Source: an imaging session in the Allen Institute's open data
# Ten motor cortex cells, each with a veto

For seven minutes, ten cells in a mouse's motor cortex controlled a water port together. They drove it forward only while all ten were above their thresholds, so any one of them could stall it. This sounds like a demand for tight cooperation, but the cells met it with almost none. Their resting fluorescence would have been enough, and their drive on the port weakened as the session went on.

The cells' most organised activity came around the moment the mouse began to lick. They brightened in a broadly repeatable order, gave the port its final push, and mostly subsided as it arrived, while the tongue kept working. The cell with the largest surge before reward had taken no part in the group's spontaneous episodes a few minutes earlier. Whether a trial succeeded, meanwhile, depended heavily on something outside the brain: the microscope kept losing its place.

## The circuit and the task

Layer 2/3 of motor cortex combines sensory and long-range input with local recurrent connections, and its neurons are active before and during movement. A brain-computer interface gives chosen cells a direct effect on the world. In the published version of this task, one neuron moves the port. That neuron roughly doubles its response within 40 trials while most of its neighbours change little, and local connections change most among cells that are active before the trial begins (Daie et al., 2026, preprint, PMC12991118).

This session used ten cells instead of one. They lay 150 µm deep in primary motor cortex, in upper layer 2/3, in a head-fixed, water-restricted female about ten months old. They carried the calcium indicator XCaMP-G and were imaged 58 times a second. Their cell class and the mouse's previous training are not documented. Percent changes below refer to a cell's usual brightness, an indirect measure of firing that includes light from surrounding fibres.

The cells were first recorded for about 100 seconds with no stimulus. In the task, a sound started each trial, and the cells had ten seconds to move the port 7 mm to the mouth, where a lick released water. The mouse earned water on 23 of 34 completed trials, with the port arriving after a median of 7.2 seconds. Every measurement below comes from these ten hand-picked cells in this one mouse.

## 1. The cells agreed mostly by default

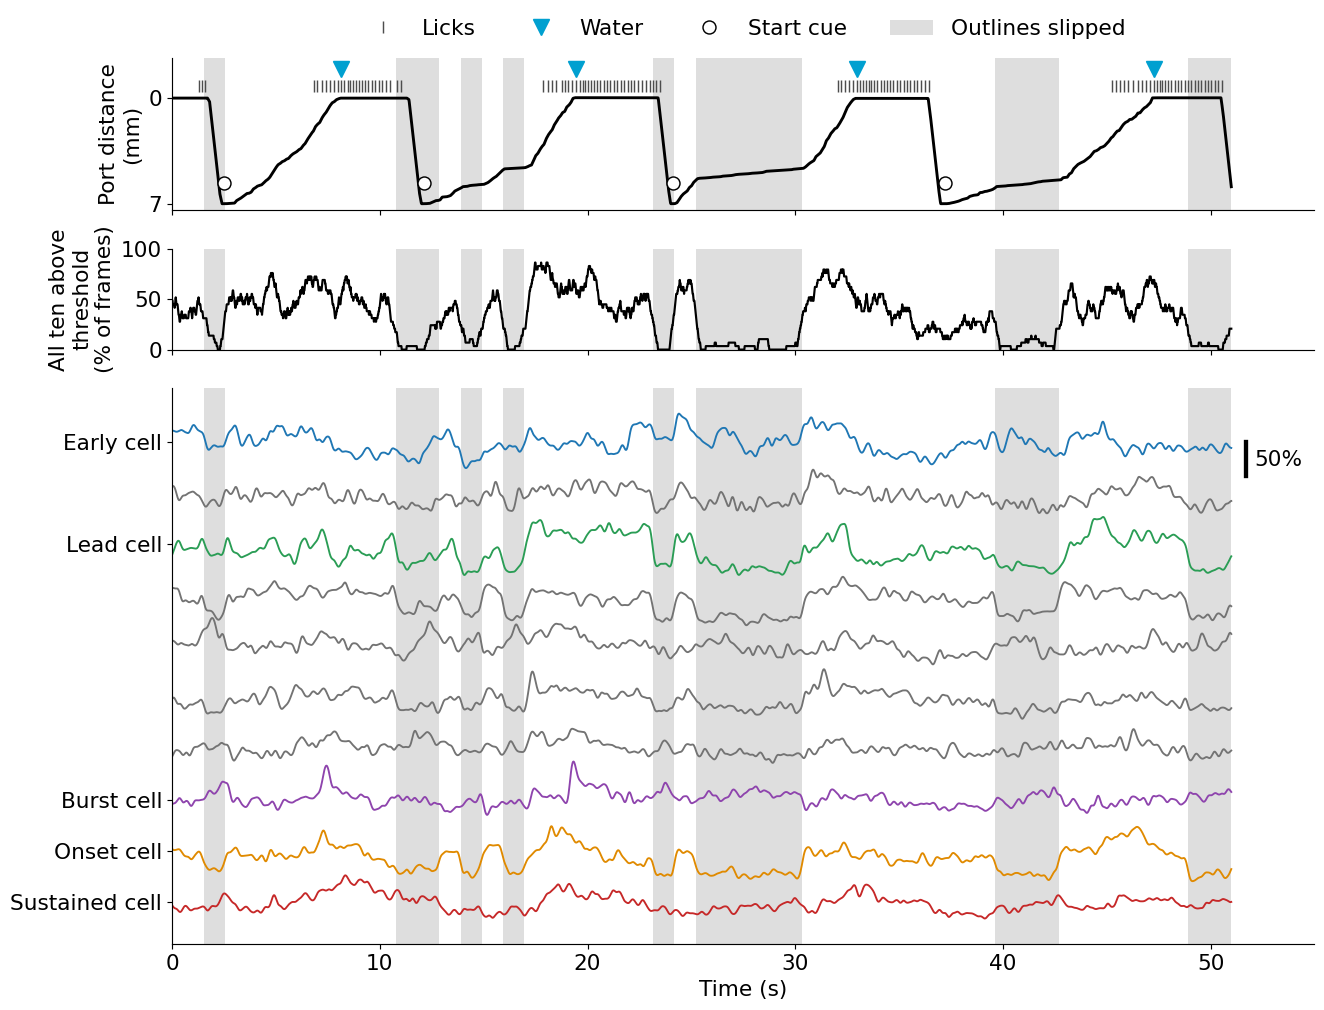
The figure shows four consecutive trials, with the port at the top and the ten cells below. Five cells are named for their behaviour around licking. Grey bands mark times when the outlines used to measure the cells slipped out of place, a fault described in section 6. Descriptions of the cells' responses leave those times out.

Apart from a slight constant creep, the port's speed followed the geometric mean of the ten cells' brightness above threshold. That is a product, so a single zero cancels it. This rule reproduces the outcome of all 34 trials, and the port's arrival time with a median error of 0.12 seconds.

The thresholds were low, however. Each cell exceeded its own in 75 to 99% of frames, and all ten did so together in 43%. Had the cells fluctuated independently, they would still have agreed in 41%. Their real coordination added only about 9% to the average drive. They also agreed nearly as often between trials (41%) as during them (44%).

Resting activity would have been enough. Under the same rule, the ten cells at rest agreed in 61% of frames and would have completed every simulated trial, in a median of 4.7 seconds. This was probably built in: the thresholds, about 60% of each cell's resting brightness, appear to have been set from that recording. In the first minute of the task, before several cells faded, agreement was 68%.

Frame-to-frame flicker made up two thirds or more of each cell's variance, so most individual vetoes were probably chance dips in collected light. The port summed hundreds of frames and thereby reported how far the dimmest cells sat above their thresholds. A reward here is weak evidence that the mouse controlled anything.

## 2. The cells brightened in order around the first lick

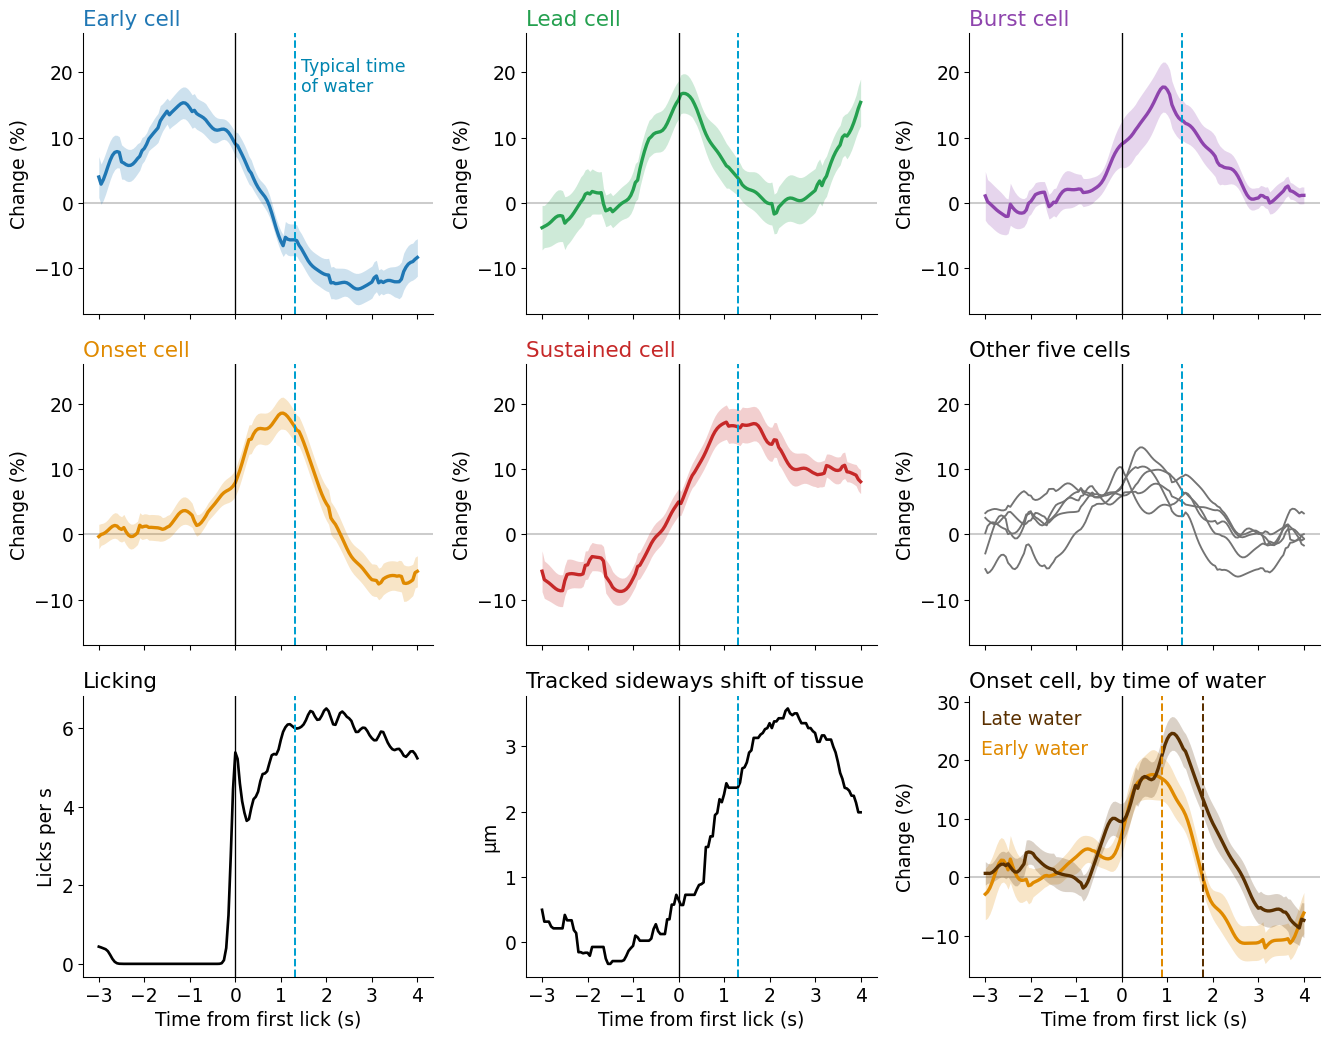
The curves are averages over 27 bouts of licking, with shading for the standard error. The tongue first touched the port when it was a median of 2.2 mm from its goal. On rewarded trials that was 1.3 seconds before water. Because this moment fell anywhere from 1.8 to 9.6 seconds after the cue, activity tied to it can be told apart from a response to the sound.

The group was already 7% brighter in the half second before contact than it had been a few seconds earlier. That exceeds the 4% expected simply because bright cells bring the port within reach (p = 0.03). In the first second of licking, eight of the ten cells were reliably raised, by 7 to 19%, perhaps partly through background glow.

They did not rise as one. The early cell was high during the approach and peaked about 1.1 seconds before contact. The lead cell reached half its rise 0.7 seconds before contact and peaked 0.1 seconds after it, then rose again at about four seconds, late in drinking. The burst cell and the onset cell peaked at 0.9 and 1.0 seconds. The sustained cell levelled off at about the same time and stayed up. Each of these five peaked 15 to 19% above its usual brightness.

The broad order held. Early, lead and sustained cells kept their average sequence in 96% of resamplings of the bouts. The order of all ten typically matched between random halves of the bouts with a rank correlation of 0.75, but some divisions gave only about 0.4. Fine differences among the later cells should not be trusted.

The cue itself did little. The group rose by an unreliable 2% after the 13 cues that could be assessed. Two cells rose more, but most cues followed a lull in drive and the port's retreat, so even these need not be responses to sound.

A plausible mechanism is that the cells take part in successive stages of one action: attending to the approaching port, setting the posture and jaw, and reaching with the tongue. In the tongue and jaw area of motor cortex, activity ahead of a lick is known to predict its direction and contribute to small preparatory jaw movements (Mayrhofer et al., 2019, PMC6859494). Here, though, only contact was sensed. The lead cell could equally be following whisker touch or licks that fell short, so its head start does not prove planning.

## 3. A surge finished the trial and ended as the port arrived

Because the same cells drove the port, their response around licking fed back on the task. The port moved at 1.2 mm per second one to three seconds before the first lick and at 1.9 between that lick and arrival. It sped up on 21 of the 23 rewarded trials, typically starting before contact. In the last second of travel, all ten cells agreed in 61% of frames.

Some rise before reward is guaranteed, since bright cells are what bring the port in. That selection does not explain the size of the surge. Simulated trials started at random moments ended with the group 3% above its average, whereas real trials ended with it 8% above. For the onset cell, the figures were 4% and 16%.

The surge then collapsed. Between the second before water and the period one to three seconds after it, the group fell by 11 percentage points, against 5 expected from selection. The onset cell fell by 25 points, declined on all 22 measurable trials, and ended below its usual level. Yet the tongue did not slow, making about six licks per second both just before water and afterwards.

These cells therefore did not simply report the rate of licking. The surge also lasted longer when the port took longer (last panel above). Two seconds after the first lick, the onset cell was still 10% above its usual level on the 12 trials with late water, but 3% below it on the 11 with early water (p = 0.003). Selection would give a gap of only about 2 points. The cell typically peaked 0.4 seconds before water, too early for taste to start its decline. It may be active while the tongue stretches for a distant port, or while water is expected.

One guess is that the task closed a helpful loop. Baseline fluorescence brought the port near, the nearby port prompted the mouse to reach for it, and the activity that accompanied reaching pulled it the rest of the way. Such a loop would look purposeful without requiring any new skill.

## 4. Two cells changed places during drinking

The early and sustained cells were the main exceptions to this brief pattern. From the approach to established licking, the sustained cell rose by 22 percentage points and the early cell fell by 21. Both changed in these directions on 20 of 23 measurable bouts. Averaged over all ten cells, the same comparison gave just one point, so the group's mean concealed the exchange.

The pair could belong to competing populations, one active while the mouse waits and one while it drinks, perhaps separated by local inhibition. A general rise in arousal, or in background glow, would not easily push two cells in opposite directions.

Tissue movement could, and this is the least secure of the cellular findings. Licking shifted the brain sideways by about 3.5 µm, with a time course much like that of the two cells. Allowing for measured tissue position left only 7 and 8 points of their changes. That allowance may remove real activity too, because licking and movement occur together. The sustained cell barely changed when its outline was displaced by more than twice that distance, which argues against a sideways artefact in that cell. Movement in depth remains possible, and shifts of a few micrometres are known to mimic activity in small structures such as synapses (Ryan et al., 2020, PMC7318612).

Movement also inflated the brief responses. The outlines followed the tissue only once a second, and a 2 µm mismatch changed some cells' brightness by 6 to 8%. This lag explains an estimated quarter of the group's rise and of the port's acceleration, including the whole rise of the cell that vetoed most often. The lead cell kept four fifths of its rise before contact, and the onset cell's fall after water was still 25 points.

## 5. Licking grouped the cells differently from rest

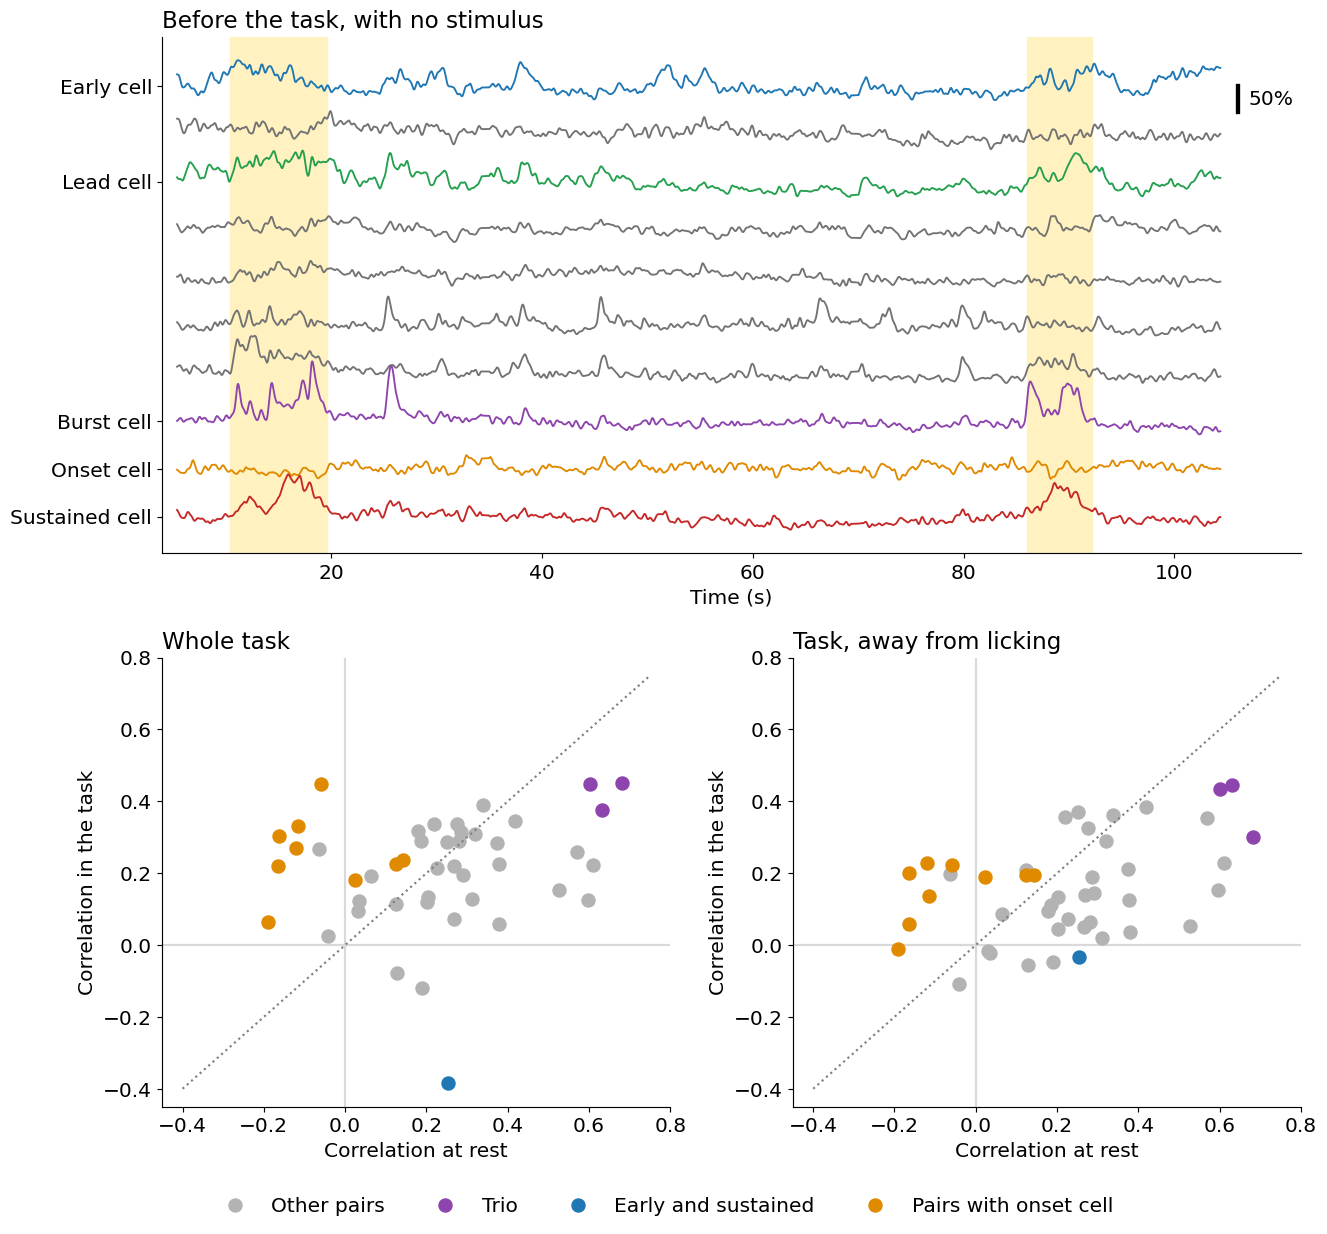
Before the task, the circuit produced two prolonged episodes, shaded yellow, lasting about nine and six seconds. Four cells brightened by 30 to 40% on average, including the lead, burst and sustained cells, and the early cell rose by 18%. The other five barely changed. The tissue also shifted during both episodes, in the same direction as during licking. They may have been bouts of grooming or mouth movement, but behaviour was not recorded then.

One trio stayed together in both conditions. The burst cell, the sustained cell and a third cell had a mean correlation of 0.64 at rest and 0.42 in the task. All three were insensitive to displacement of their outlines, which argues against shared sideways motion, though not against shared background glow.

The onset cell behaved quite differently. It sat out the spontaneous episodes, dimming by 6%, although it later gave the largest surge before reward. Its average correlation with the other nine went from about zero at rest (−0.06) to +0.25 in the task. The early and sustained cells went the other way, from +0.25 to −0.37, possibly through tissue movement.

Overall coupling was similar in the two conditions, averaging 0.22 at rest and 0.20 in the task. But across the 45 pairs, the two patterns correlated at only 0.18, or 0.37 without the onset cell. Each pattern matched itself better between halves, at 0.59 for rest and 0.77 for the task. Much of the difference came with licking. More than a second away from any lick, the match to rest rose to 0.43, the onset cell's coupling fell to 0.16, and the opposition between the early and sustained cells vanished.

The onset cell's partnerships were as strong in the first half of the task as in the second. A change of input is therefore more likely than gradual rewiring. The trio may share a drive that accompanies many movements, while the onset cell needs something that only the task supplies, such as an object within reach. That is a guess resting on two spontaneous episodes.

## 6. An apparent shutdown of the circuit came from the microscope

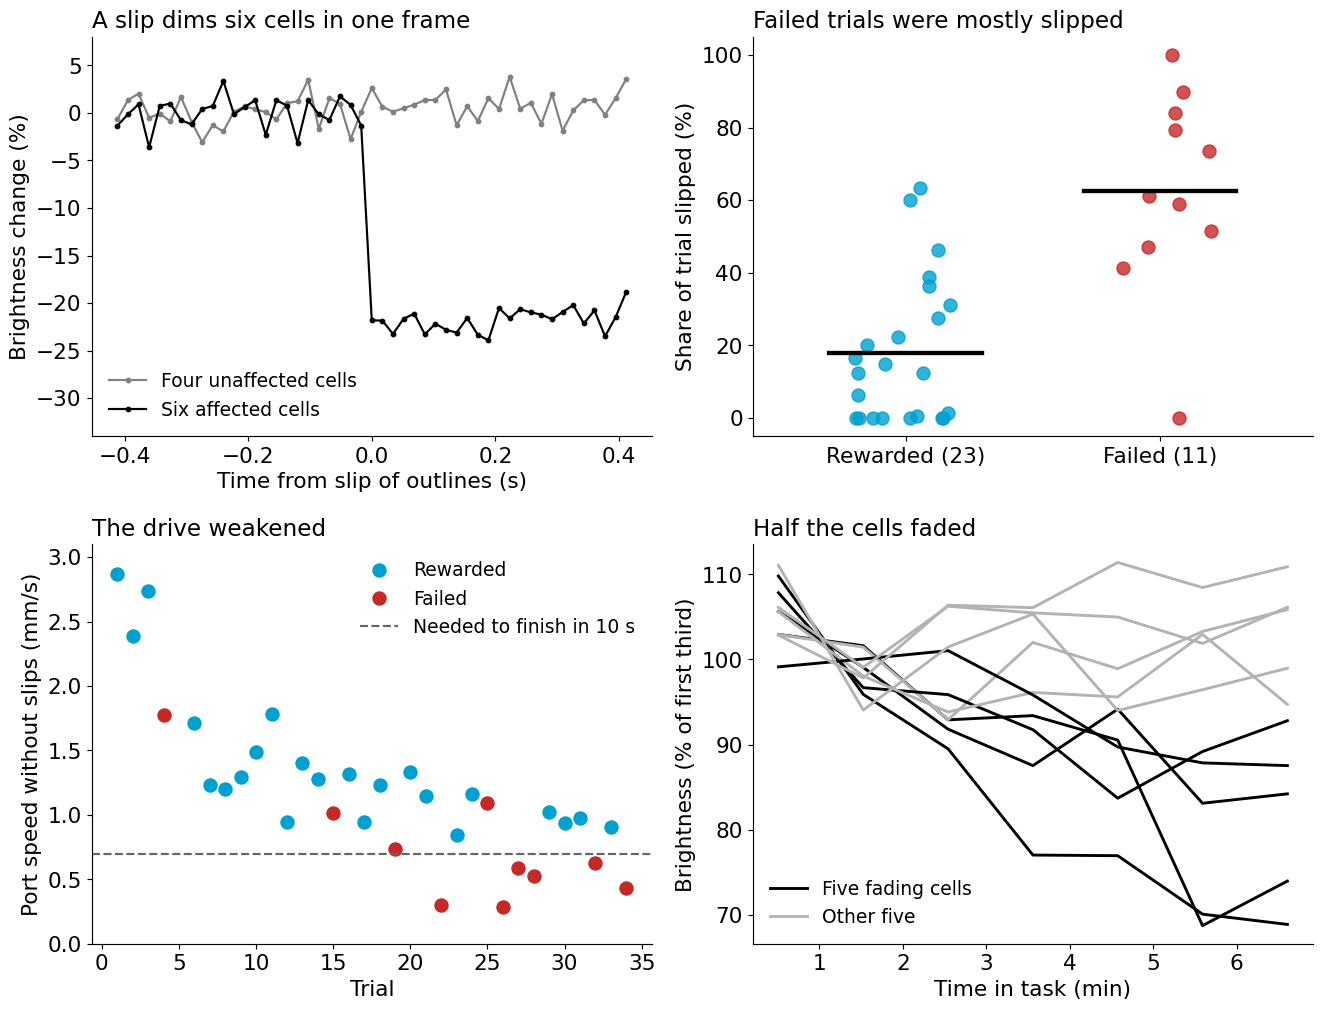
Again and again during the task, six cells dimmed together by 15 to 30%, typically for two seconds and once for thirteen. This resembles a cortical network dropping into a quiet state. The timing shows that it was not one.

The dimming was complete within a single 17-millisecond frame, far faster than the cells' calcium signals decayed. It fell on exactly the frame at which the microscope's motion tracker updated the cell outlines, moving them about 9 µm. Real movement would have dimmed the cells first, and the update would have restored them. Here the update did the damage, most likely because the tracker had matched the image to the wrong reference depth. The other four cells changed by less than 5%.

These slips occupied 33% of the task. Because every cell held a veto, moderate dimming nearly stopped the port. Agreement fell from 43% of frames to 4%, and speed fell from 1.1 to 0.15 mm per second. Slips covered 62% of the average failed trial and 18% of the average rewarded one (p < 0.001). With slipped periods removed, simulated trials succeeded 89% of the time instead of 57%.

Slips were not independent of the animal. They filled 14% of licking time and 42% of other time, so posture may have influenced when the tracker failed. They also do not explain every failure. One failed trial had no slip, and five others, all in the second half, had too little drive even in their unslipped moments.

## 7. The group's drive faded instead of growing

With the outlines in place, the cells' drive fell from the equivalent of 1.5 mm per second in the first third of the session to 0.8 in the last. The decline across trials was strong (rank correlation −0.80), while slips showed no steady trend. The mouse succeeded on 14 of the first 17 trials and 9 of the last 17, a difference too small to be certain on its own.

Five cells accounted for the loss. They dimmed by 10 to 30%, while the other five changed by between −2 and +11%. Restoring those five to their early brightness would have recovered all of the lost drive. Their dimmest moments faded as much as their typical ones, so the change was in baseline and not merely in the number of bursts. The fading need not reflect practice, since the drive also fell during the rest recording, from 2.1 to 1.3 mm per second. A shift of focus, uneven bleaching and a decline in steady firing as arousal waned could each produce this, and the recording cannot separate them.

Two observations hint at adaptation. Measured from usual brightness, the surge before reward grew from about 9% to 11% (p = 0.05), although a fading baseline would itself leave only the larger surges able to win. The burst cell produced 4 large transients in the first half and 14 in the second. Ten of the 18 came close to a first lick, in windows covering only 19% of the time. But its late rate, 3.9 per minute, merely matched its resting rate of 4.2. Neither observation establishes learning.

## What the session suggests

These ten cells in upper motor cortex were organised chiefly around reaching for the port with the tongue. They had different timings within that action, and partly different partnerships outside it. Nothing shows that they learned to act as a unit, though seven minutes with unreliable feedback is a poor test of whether they could.

The rule may itself have worked against learning. When one neuron drives the port, its bursts have visible consequences. When ten are multiplied, doubling one cell's margin above threshold raises the speed by only 7%, while a dip in another momentarily cancels it altogether. If cortical plasticity depends on linking a cell's activity to its outcome, these cells were given very little to go on.

